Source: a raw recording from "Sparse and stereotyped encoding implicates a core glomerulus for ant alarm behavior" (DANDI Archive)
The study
The authors image living clonal raider ants (Ooceraea biroi) by two-photon microscopy while giving alarm pheromones, general odorants or paraffin oil (negative control), to ask how alarm pheromones are represented across antennal lobe glomeruli and how alike this is between individuals.

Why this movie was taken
It is one of many recordings, from the unilateral alarm pheromone set, and was not chosen for what it shows. A worker aged 91-98 days expresses GCaMP6s in olfactory sensory neurons (ObirOrco-QF2, 15xQUAS-GCaMP6s; also ie1-DsRed); their axons end in glomeruli, which brighten as calcium rises. The alarm pheromone 4-methyl-3-heptanol (12%) is given from 2.3 to 7.3 s. Right antennal lobe; up is lateral, right anterior, though the picture may be rotated or mirrored. Left: fluorescence, dim planes brightened. Right: rise over the first two volumes, black 0% or less, white +277%; falls are not shown. Each frame is a maximum projection of 8 of 33 planes (35-140 µm deep, 15 µm apart), so depth is lost. 40 frames, about 1.2 s apart, 0-47.18 s; 0.385 µm per pixel. Sideways shifts were corrected; depth drift may leave speckle, patches or bright edges. No bleaching correction is stated.

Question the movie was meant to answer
Does calcium signal in the antennal lobe change around the odour, and if so where, when and for how long?

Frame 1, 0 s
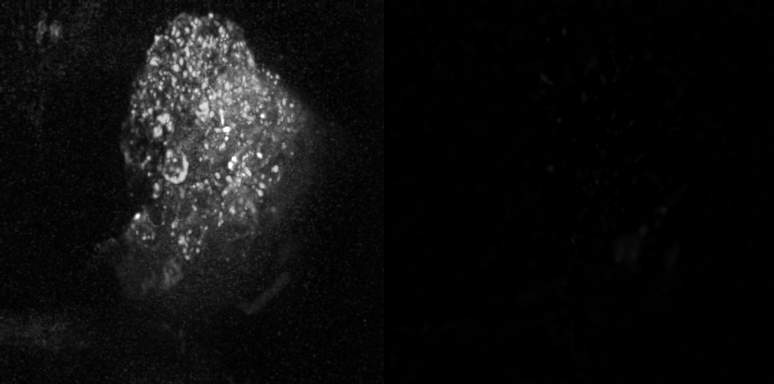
The antennal lobe, the ant's first olfactory relay, is at rest, about 2 s before the alarm pheromone arrives. Olfactory sensory neurons in the antenna send their axons here. In insects generally, neurons expressing the same odorant receptor converge on one or a few glomeruli, where they synapse onto projection neurons and local interneurons; clonal raider ants have roughly 500 glomeruli. An odorant that opens receptor-Orco channels depolarises these neurons, spikes invade their terminals, and calcium enters and brightens GCaMP6s. The signal therefore reports sensory input to the lobe, not its output.

Resting GCaMP6s already outlines the lobe as a compact mass packed with bright spots and a few curved or ring-like profiles, probably axon bundles, terminals and the sensory rims of glomeruli. Overlapping depths make individual glomeruli hard to separate, and steady brightness may reflect reporter amount as much as calcium. The change map is almost black, with only faint scattered flecks, so no glomerulus stands out as active; this volume is also part of the baseline, so little rise is expected.

The experiment now asks whether 4-methyl-3-heptanol recruits a few glomeruli or many, and whether their calcium outlasts the 5 s pulse.

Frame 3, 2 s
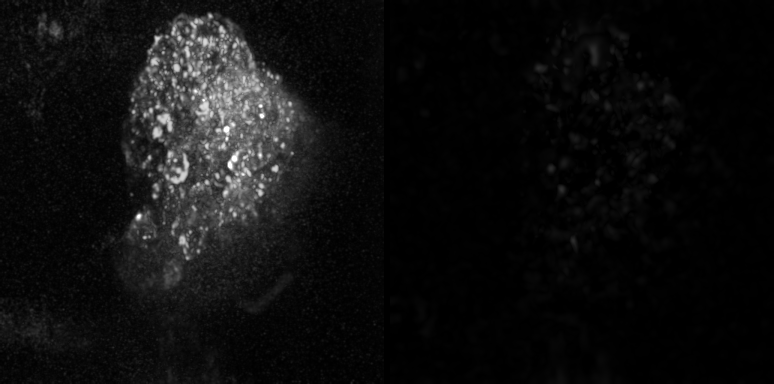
The sensory terminals show no convincing odour response yet, although the alarm pheromone is just arriving (about 2.3 s). Faint rises are scattered over most of the lobe, plus a weak curved patch near its lateral end. This is the first volume outside the baseline, so small differences show more readily than before.

The lobe has probably shifted slightly in depth: a thin process above a bright central spot has faded while a neighbouring spot has appeared, as expected when different slices of the same axons and terminals come into the imaged planes. Calcium entering a recruited glomerulus would more likely brighten it as a coherent unit. The lateral patch is the one to watch, since it could be an early input or an edge produced by that shift.

Odour must still reach the antenna, open receptor-Orco channels and drive spikes to the terminals, and GCaMP6s then takes some tenths of a second to brighten, so a strong signal this early is not required.

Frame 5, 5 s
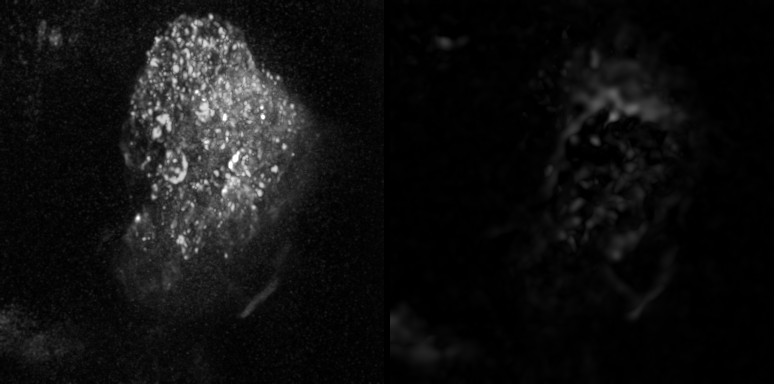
About 3 s into the pulse, the lobe changes visibly for the first time, but tissue movement probably explains much of it. Little differed at 4 s; by 5 s a weak, smooth arched band crosses the lateral half of the lobe, with a thin limb running along one side and patchy rises across the middle.

Odour-driven calcium entry into terminals would fit this timing. However, a thin arc following a boundary suggests tissue sliding through the imaged planes more than glomeruli filling with calcium. A rod-like structure outside the lobe faded at 4 s and is now brighter and displaced, and tissue well away from the lobe has changed too. The brain has therefore probably moved, perhaps through muscle contraction or haemolymph pressure; whether the pheromone provoked this is unknown.

The broader part of the band could still hide real sensory input. The lateral streak noted earlier has persisted without growing clearly, which weakens its case as an early response.

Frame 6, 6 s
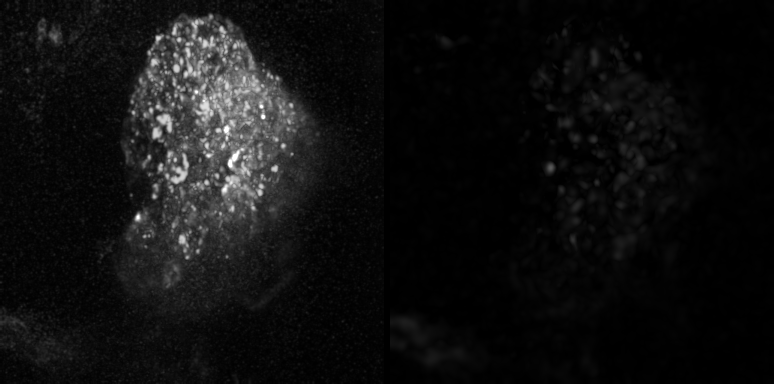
The arched rise across the lateral half of the lobe has vanished within a single volume, although the pheromone pulse still has about 1 s to run. Sustained calcium entry into sensory terminals should not collapse this completely under continuing odour, especially as GCaMP6s dims slowly. The loss therefore strengthens the view that the arch came mainly from brain movement, though a very brief input cannot be excluded. The rod-like structure outside the lobe faded at the same time, as if the tissue had slid back towards its earlier depth.

The return is incomplete: tissue well outside the lobe still differs from baseline, and a faint rounded profile has appeared near the lobe's medial end.

What remains in the lobe is weak, scattered speckle and one compact spot, apparently beside a bright curved axon or glomerular profile. The spot could be local sensory input or a displaced edge; persistence in later volumes would help decide. No glomerulus yet shows a convincing odour response.

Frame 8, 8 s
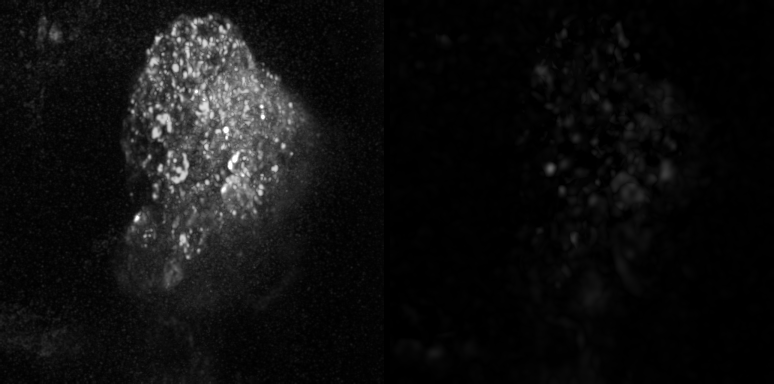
The lobe now shows its first plausible odour-evoked input, starting as the pulse ends. An oval patch about 5 by 7 µm, near what is labelled as the anterior margin, stood at about 13% above baseline at 6 s, then reached 32% at 7 s and 46% by 8 s. This lateness fits the preparation: in a related study from the same group, odour air reached the ant through a delayed valve system, the first five volumes served as baseline before responses were typically detected, and peaks were taken over volumes 9 to 14 [PMC11265976]. In another trial of the same pheromone in this ant, a patch at the matching site also first rose at about 7 s.

Beside the bright, elongated profile in the middle of the lobe, a cluster of two or three rounded, adjoining units has brightened too, in raw GCaMP6s as well. A weaker patch has appeared near the lateral edge.

Movement remains a rival explanation for the cluster. At 7 s the medial border and the rod outside the lobe brightened again, but both had faded by 8 s, as had most of the change outside the lobe.

The compact spot was already raised at 2 s, too early for odour, so displaced bright tissue still explains it best.

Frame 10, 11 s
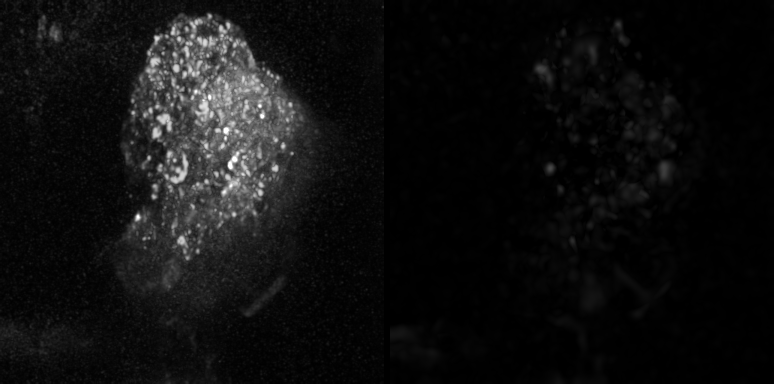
The oval patch now looks like the best candidate for odour-driven calcium entry into sensory terminals. It holds at about 54% above baseline by 11 s, having climbed from near 13% at 6 s, and it barely changes while other structures flicker. Its smooth rise over several volumes fits a slow input outlasting the pulse, though one site cannot exclude a lasting local displacement.

The cluster of adjoining units beside the elongated profile behaves differently. It stayed bright at about 10 s, then faded to a weak patch by 11 s, in raw GCaMP6s as well. Two volumes of elevated signal followed by decay would fit a brief calcium rise in the terminals of one or a few glomeruli.

Movement weakens that reading. At 10 s the cluster had a sharp, straight upper edge, unlike a glomerular border and suggestive of tissue shifting during scanning. As the cluster faded, the rod outside the lobe sharpened again and the elongated profile broke into separate spots, so its units may simply have left the imaged planes.

The patch near the lateral edge has also strengthened, while the compact spot, raised since before odour could act, has not followed the oval's time course.

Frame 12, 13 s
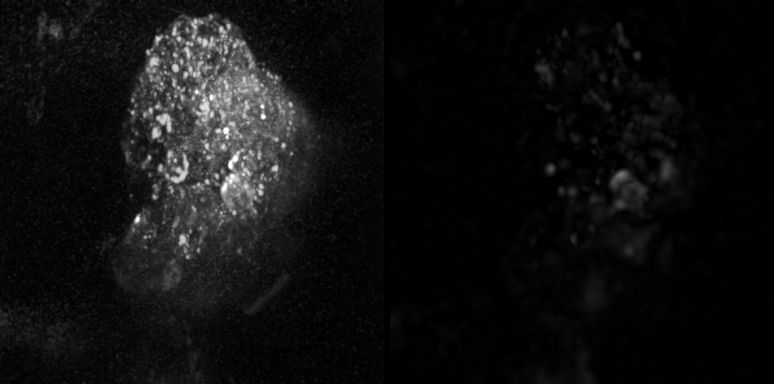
The sensory terminals in the cluster beside the elongated profile are bright again, nearly 6 s after the pulse ended. They stayed weak at 12 s, then within one volume two or three adjoining rounded units reappeared in the same place, in raw GCaMP6s as well as in the change map, with a fainter patch on their medial side. The fade at 11 s therefore probably did not show calcium being cleared, as I suggested; the units more likely left the imaged planes.

The rod outside the lobe supports this: it was sharp at 12 s and faded as the cluster returned, the same opposition as before. Yet the rod also faded at 4 and 6 s without the cluster appearing. If those depths were similar, these glomeruli have gained calcium since then and are seen only intermittently. A different depth offset, or renewed input, remains possible.

The oval patch holds at about 57% above baseline through these changes, which favours a sustained sensory input there over the passing shifts that alter its neighbours. The patches at the lateral end weakened, and the compact spot held steady.

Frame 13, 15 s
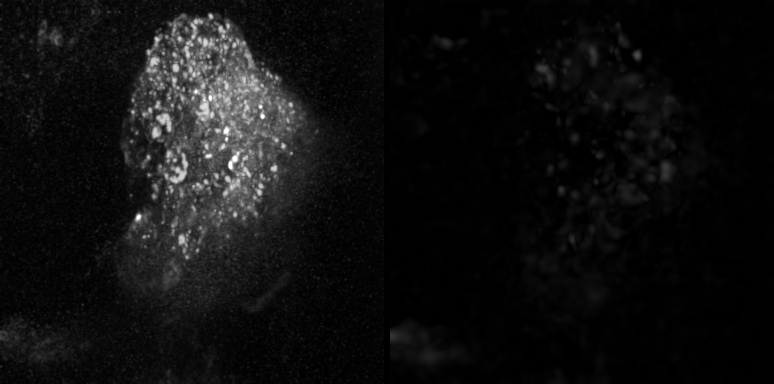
The sensory terminals in the cluster have dimmed again within a single volume, more likely because they left the imaged planes than because their calcium was cleared. The rounded units fell to a weak, flattened patch in both raw GCaMP6s and the change map, while the elongated profile beside them split into separate spots, as at 11 s. Calcium loss should dim a glomerulus without rearranging its neighbours. With planes 15 µm apart, a small glomerulus could slip into a gap.

Tissue well outside the lobe has brightened at the same time, supporting movement. However, the rod stayed faint instead of sharpening as the cluster faded, so my opposition between the two was too simple and is weak evidence for hidden, lasting calcium.

The compact spot has now largely faded, so it reads best as displaced tissue. The oval patch stays near 50% through this shift, which supports slow sensory input about 7 s after the pulse. No widespread recruitment of glomeruli is visible.

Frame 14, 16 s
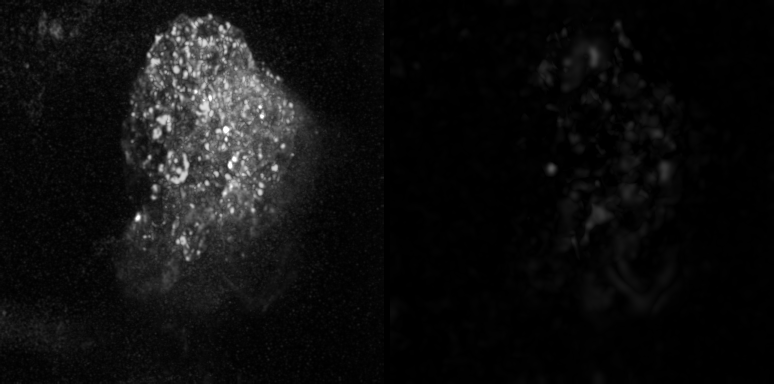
The lobe has mostly shifted again, and no new convincing sensory input appears about 9 s after the pulse. Paired, V-shaped bands have formed beyond its medial part where the rod lay, while the distant tissue that brightened at 15 s has dimmed. Separate tissues changing together, along thin borders, fit the brain sliding through the imaged planes better than calcium entering terminals.

A triangular patch with a tapering tail has also appeared in the lobe's medial half. It could be sensory input, but its angular outline is unlike a rounded glomerulus and it arose alongside the shift.

The compact spot has returned sharply in its old place beside the curved profile. Its loss at 15 s was therefore temporary, and a bright axon or terminal moving in and out of view still explains it best.

The cluster stays weak. The oval patch persists at nearly the same strength, while the patch near the lateral edge has dimmed as a curved neighbour brightened. The oval therefore remains the one steady candidate for odour-evoked input, and the lateral pair probably reflects movement.

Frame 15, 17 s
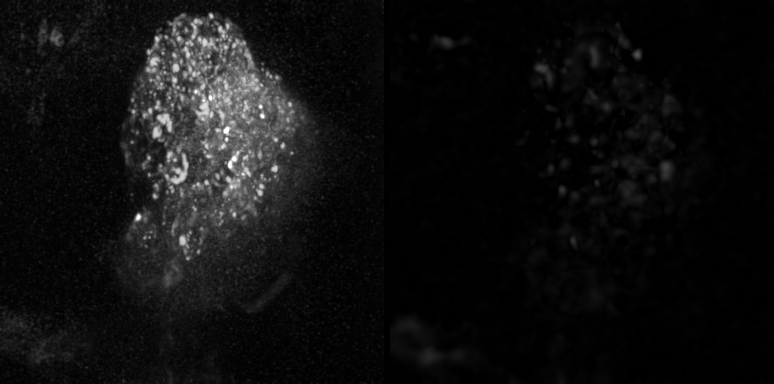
The brain has probably shifted again, and the sensory terminals show no new convincing input about 10 s after the pulse. The triangular patch in the medial half of the lobe and the V-shaped bands beyond it vanished together within one volume, while the rod sharpened again. This counts against the triangle as odour-driven calcium and suggests that displaced tissue made both.

Tissue well outside the lobe has brightened again, yet the rod region shows almost no rise over baseline. The preparation therefore may not move as one rigid block, so no single structure can reliably report depth for the whole lobe.

The compact spot has disappeared again, as expected for a small bright axon or terminal slipping between planes. The cluster remains weak. The oval patch holds its place and strength through this shift too, making it the steadiest candidate for slow sensory input. The patch near the lateral edge has brightened again while its curved neighbour dimmed, so movement probably explains that pair.

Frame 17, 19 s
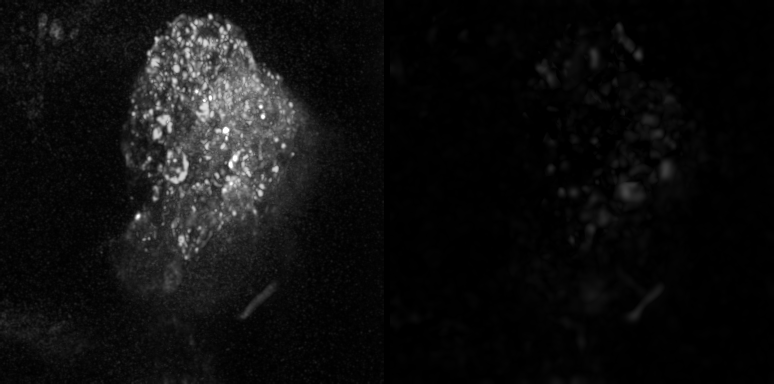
The sensory terminals in the cluster have brightened again about 11 s after the pulse, and this time it is harder to blame on depth alone. The units rose at 18 s with a sharp, straight upper edge, which suggests movement during scanning. At 19 s they remained a rounded, coherent patch, raised in raw GCaMP6s too, even though the elongated profile had broken into separate spots and the rod had sharpened. Those signs accompanied the cluster's fade at 11 s, so my explanation that it then simply left the imaged planes is weaker than I suggested.

Fluctuating or recurrent calcium in one or a few glomeruli is therefore plausible, although non-rigid movement could still shift the cluster independently. Its timing does not tie it to the odour: in another trial of this ant, the same region brightened by 1 to 2 s, too early for odour to have acted.

A chain of weak patches appeared toward the lobe's medial end as the rod sharpened, so it probably reflects displaced tissue. The oval patch persists at about 50%, still best explained by slow sensory input.

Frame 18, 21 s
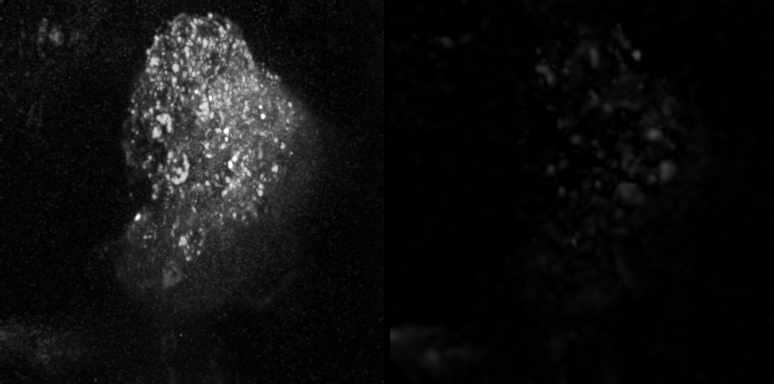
The sensory terminals in the cluster have dimmed but not gone silent, about 13 s after the pulse ended. Its rounded patch is weaker in the change map, and the diffuse GCaMP6s signal there has dropped in the raw volume too. This time the brighter neighbours, including the split elongated profile and the curved profile nearby, keep nearly the same arrangement. A partial fall in calcium is therefore more plausible than at 15 s, although a small local depth shift could do the same.

Tissue outside the lobe has clearly moved. The rod has almost vanished, leaving a faint curved band, while the distant tissue has brightened again and the chain of weak patches at the lobe's medial end has largely faded. Their loss alongside the rod supports displaced tissue rather than sensory input. A small spot lateral to the oval patch rose in this volume, but its timing with the shift makes movement likely.

The oval patch stays near 50%, so its sensory input appears to have outlasted the pulse by more than 10 s. No widespread recruitment of glomeruli is visible.

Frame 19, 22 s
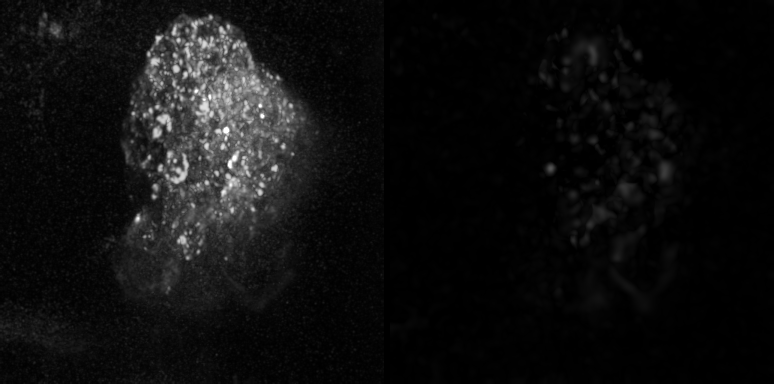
The brain has probably slid back towards a position it held at 16 s, and the sensory terminals show no clear new input about 15 s after the pulse. The compact spot beside the curved profile has returned in its old place, faint V-shaped bands have reappeared beyond the lobe's medial part with a faint version of the triangular patch, and the distant tissue has dimmed. The same changes came together at 16 s, so spot and triangle read as tissue re-entering the imaged planes, not as renewed calcium entry.

Near the lateral end, a short streak has widened into a smooth hook. Terminals around a glomerular rim could make that shape, but its arrival with the shift favours displaced tissue unless it persists.

The cluster stays weakly raised and its bright neighbours have barely moved, so the partial fall in calcium I suggested at 21 s remains possible. The oval patch persists at about 52% through yet another shift, favouring slow sensory input there. No broad recruitment of glomeruli is visible.

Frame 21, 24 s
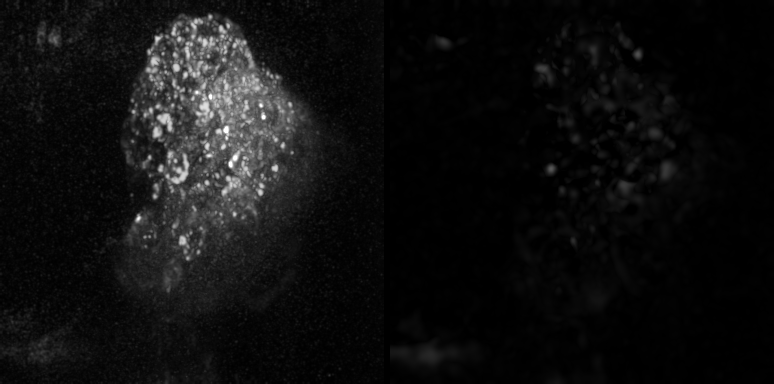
The brain has probably shifted once more, and the sensory terminals show no convincing new input about 16 s after the pulse. The V-shaped bands beyond the lobe's medial part faded by 24 s, while distant tissue brightened from 23 s and a second patch outside the lobe, on its lateral side, brightened again with it. Changes this far from the olfactory terminals cannot be glomerular input, so they point to tissue sliding through the imaged planes.

The hook near the lateral end kept its shape at 23 s, then dimmed as the patch near the lateral edge, seen earlier, came back. The two have traded places before, which favours displaced tissue for both.

The compact spot stayed bright this time, so its link to the bands and dim distant tissue, which I leaned on at 22 s, is looser than I suggested. The elongated profile has split again and the cluster is only partly raised. The oval patch persists at about 50%, so slow sensory input there remains the best explanation.

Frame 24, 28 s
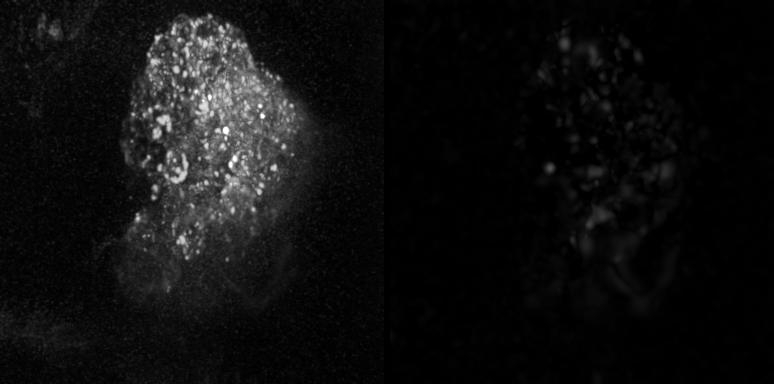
The brain has probably slid back through a depth resembling that at 16 s, and new local rises appear too late to assign to the odour, about 20 s after the pulse. At 25 s the rod sharpened, and both the compact spot and the rise across the lobe weakened. By 27 s the rod had given way to V-shaped bands, and the triangular patch with its tapering tail had returned in the medial half of the lobe. The pair has now recurred at 16, 22 and 27 s, which strengthens displaced tissue as the source of the triangle.

A squared patch between the curved and elongated profiles also appeared at 27 s and persists. Its straight edges and timing favour movement, though local calcium is possible. A rounded spot near the lateral end is new at 28 s and needs to persist to count.

The oval patch has begun to weaken, from about 52% at 27 s to 39% at 28 s. A fall after a long, steady plateau is what fading sensory input would give, though one volume is not enough to show it.

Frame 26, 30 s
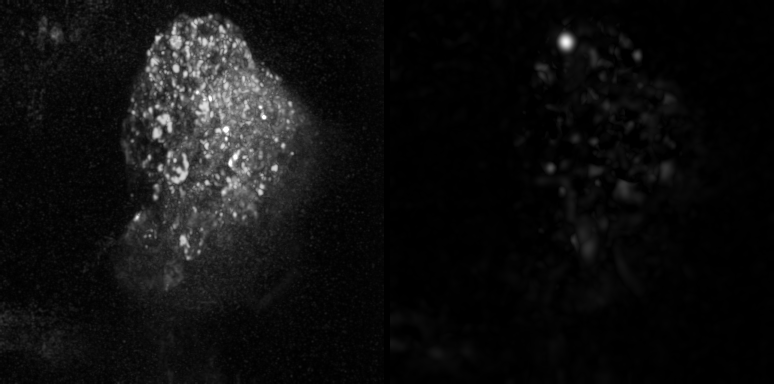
A single rounded unit near the lobe's lateral end now shows the strongest rise so far, probably calcium entering sensory terminals there. The spot first seen at 28 s has persisted, brightening at 29 s and again by 30 s to near the top of the change map's range, and raw GCaMP6s shows a round body about 5 µm across. That is about half the width of the larger rounded profiles in this lobe, so it may be a very small glomerulus or a single swollen terminal. It grew in place while the rod sharpened and then faded, so this steady rise did not follow that movement. Nearby terminals have rearranged somewhat, however, so a bright body drifting into an imaged plane remains possible.

Coming about 23 s after the pulse, the rise looks more like spontaneous or otherwise triggered input than a direct odour response, though a delayed effect cannot be excluded.

A softer patch has also appeared at the lobe's medial end since 28 s and persists; slow calcium or a lasting shift could explain it. The cluster has partly returned, again with a sharp upper edge that suggests movement. The triangle vanished as the rod sharpened, supporting displaced tissue there. The oval patch persists, weaker than before.

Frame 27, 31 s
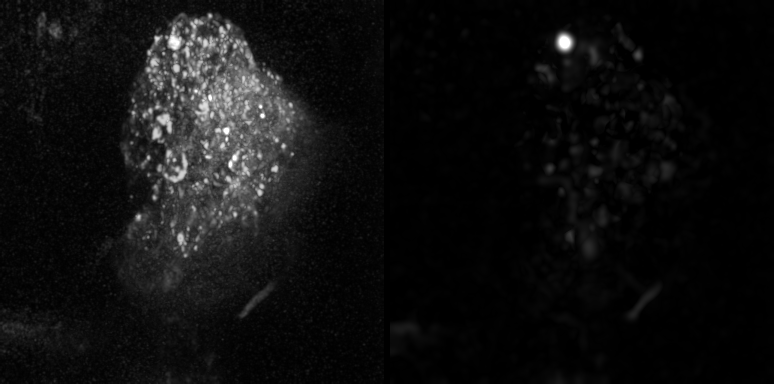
The small rounded unit near the lateral end is probably still gaining calcium in its sensory terminals, about 24 s after the pulse. It now reaches white in the change map, so any rise beyond +277% is hidden, but raw GCaMP6s there has also become brighter. The rise has built over several volumes while the body stayed about 5 µm across and moved by less than 1 µm, as expected when calcium fills an existing structure rather than when a body drifts into view. Repeated spiking that lets calcium enter faster than it is cleared, with slow GCaMP6s smoothing the climb, would do this.

The rod outside the lobe sharpened again over this interval, yet the unit kept brightening and its nearest neighbours barely changed. That weakens the drifting-body explanation further, though local movement is still possible. Pathological calcium accumulation in one small glomerulus or swollen terminal would look similar, and nothing ties the rise to the odour.

The cluster dimmed and lost its sharp upper edge as the rod returned, which again suggests displacement. The compact spot and squared patch persist, with no broad recruitment.

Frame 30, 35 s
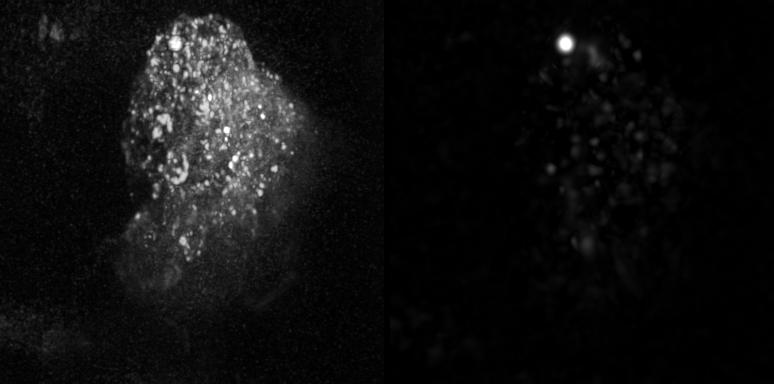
The small unit near the lateral end probably keeps its sensory-terminal calcium high, now about 28 s after the pulse ended. In mammalian sensory neurons, GCaMP6s signals from single spikes decay with a time constant near 0.7 s [PMC5898788], so a rounded unit that stays white throughout these 4 s suggests continued entry, such as sustained firing of one receptor class, or failed clearance in damaged terminals. The change map is saturated, so a plateau cannot be told from a further rise, but raw GCaMP6s also stays bright there.

The rod outside the lobe blurred, shifted and nearly vanished over the same volumes without the unit losing its high signal. This further weakens a passing depth shift as its cause, though a bright body lastingly displaced into an imaged plane is still possible.

Meanwhile the oval patch has fallen to about half its plateau, near 26%. A rise late in the pulse, a long plateau and a slow decline fit a prolonged odour-evoked input better than the flickering seen elsewhere.

A curved patch on the lateral side faded at 35 s as another beside the unit strengthened, probably from local movement. The compact spot, the squared patch and the soft medial patch persist. The unit's immediate neighbours have not joined its strong rise.

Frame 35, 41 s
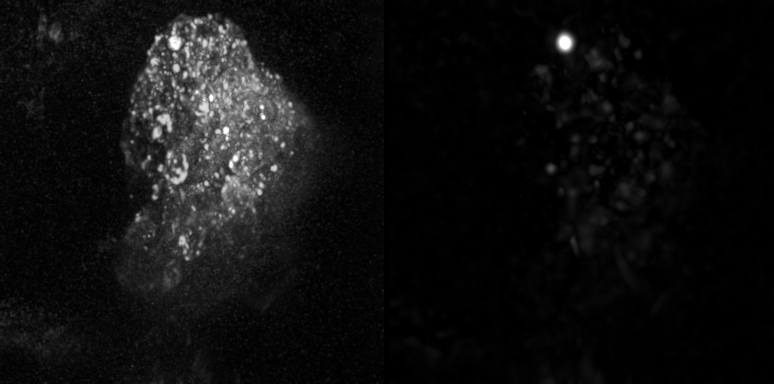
The rounded unit near the lobe's lateral end still holds its high GCaMP6s signal, about 34 s after the pulse. It has stayed white in the change map for about 10 s, and the raw signal shows no lasting decay. One brief burst of spikes would normally have decayed by now, so sustained firing or failed calcium clearance in one small glomerulus or swollen terminal fits better. Its slightly more oval outline by 41 s is too small a change to read as falling calcium.

The brain kept moving around it: V-shaped bands sharpened beyond the medial part of the lobe at 36 s, and distant tissue brightened at 39 s, then faded. The unit dimmed a little and shifted by about 1 µm at 39 s, recovering in the next volume, so movement touches it without accounting for its rise. A bright body lastingly displaced into view cannot be excluded.

By 41 s, raw GCaMP6s beside the elongated profile had brightened, yet the change map there stayed weak. Those terminals are probably only slightly above their starting level, so this looks more like returning tissue than renewed sensory input. The oval patch has sunk to about 25%, and the soft medial patch has faded too. No broad recruitment is visible.

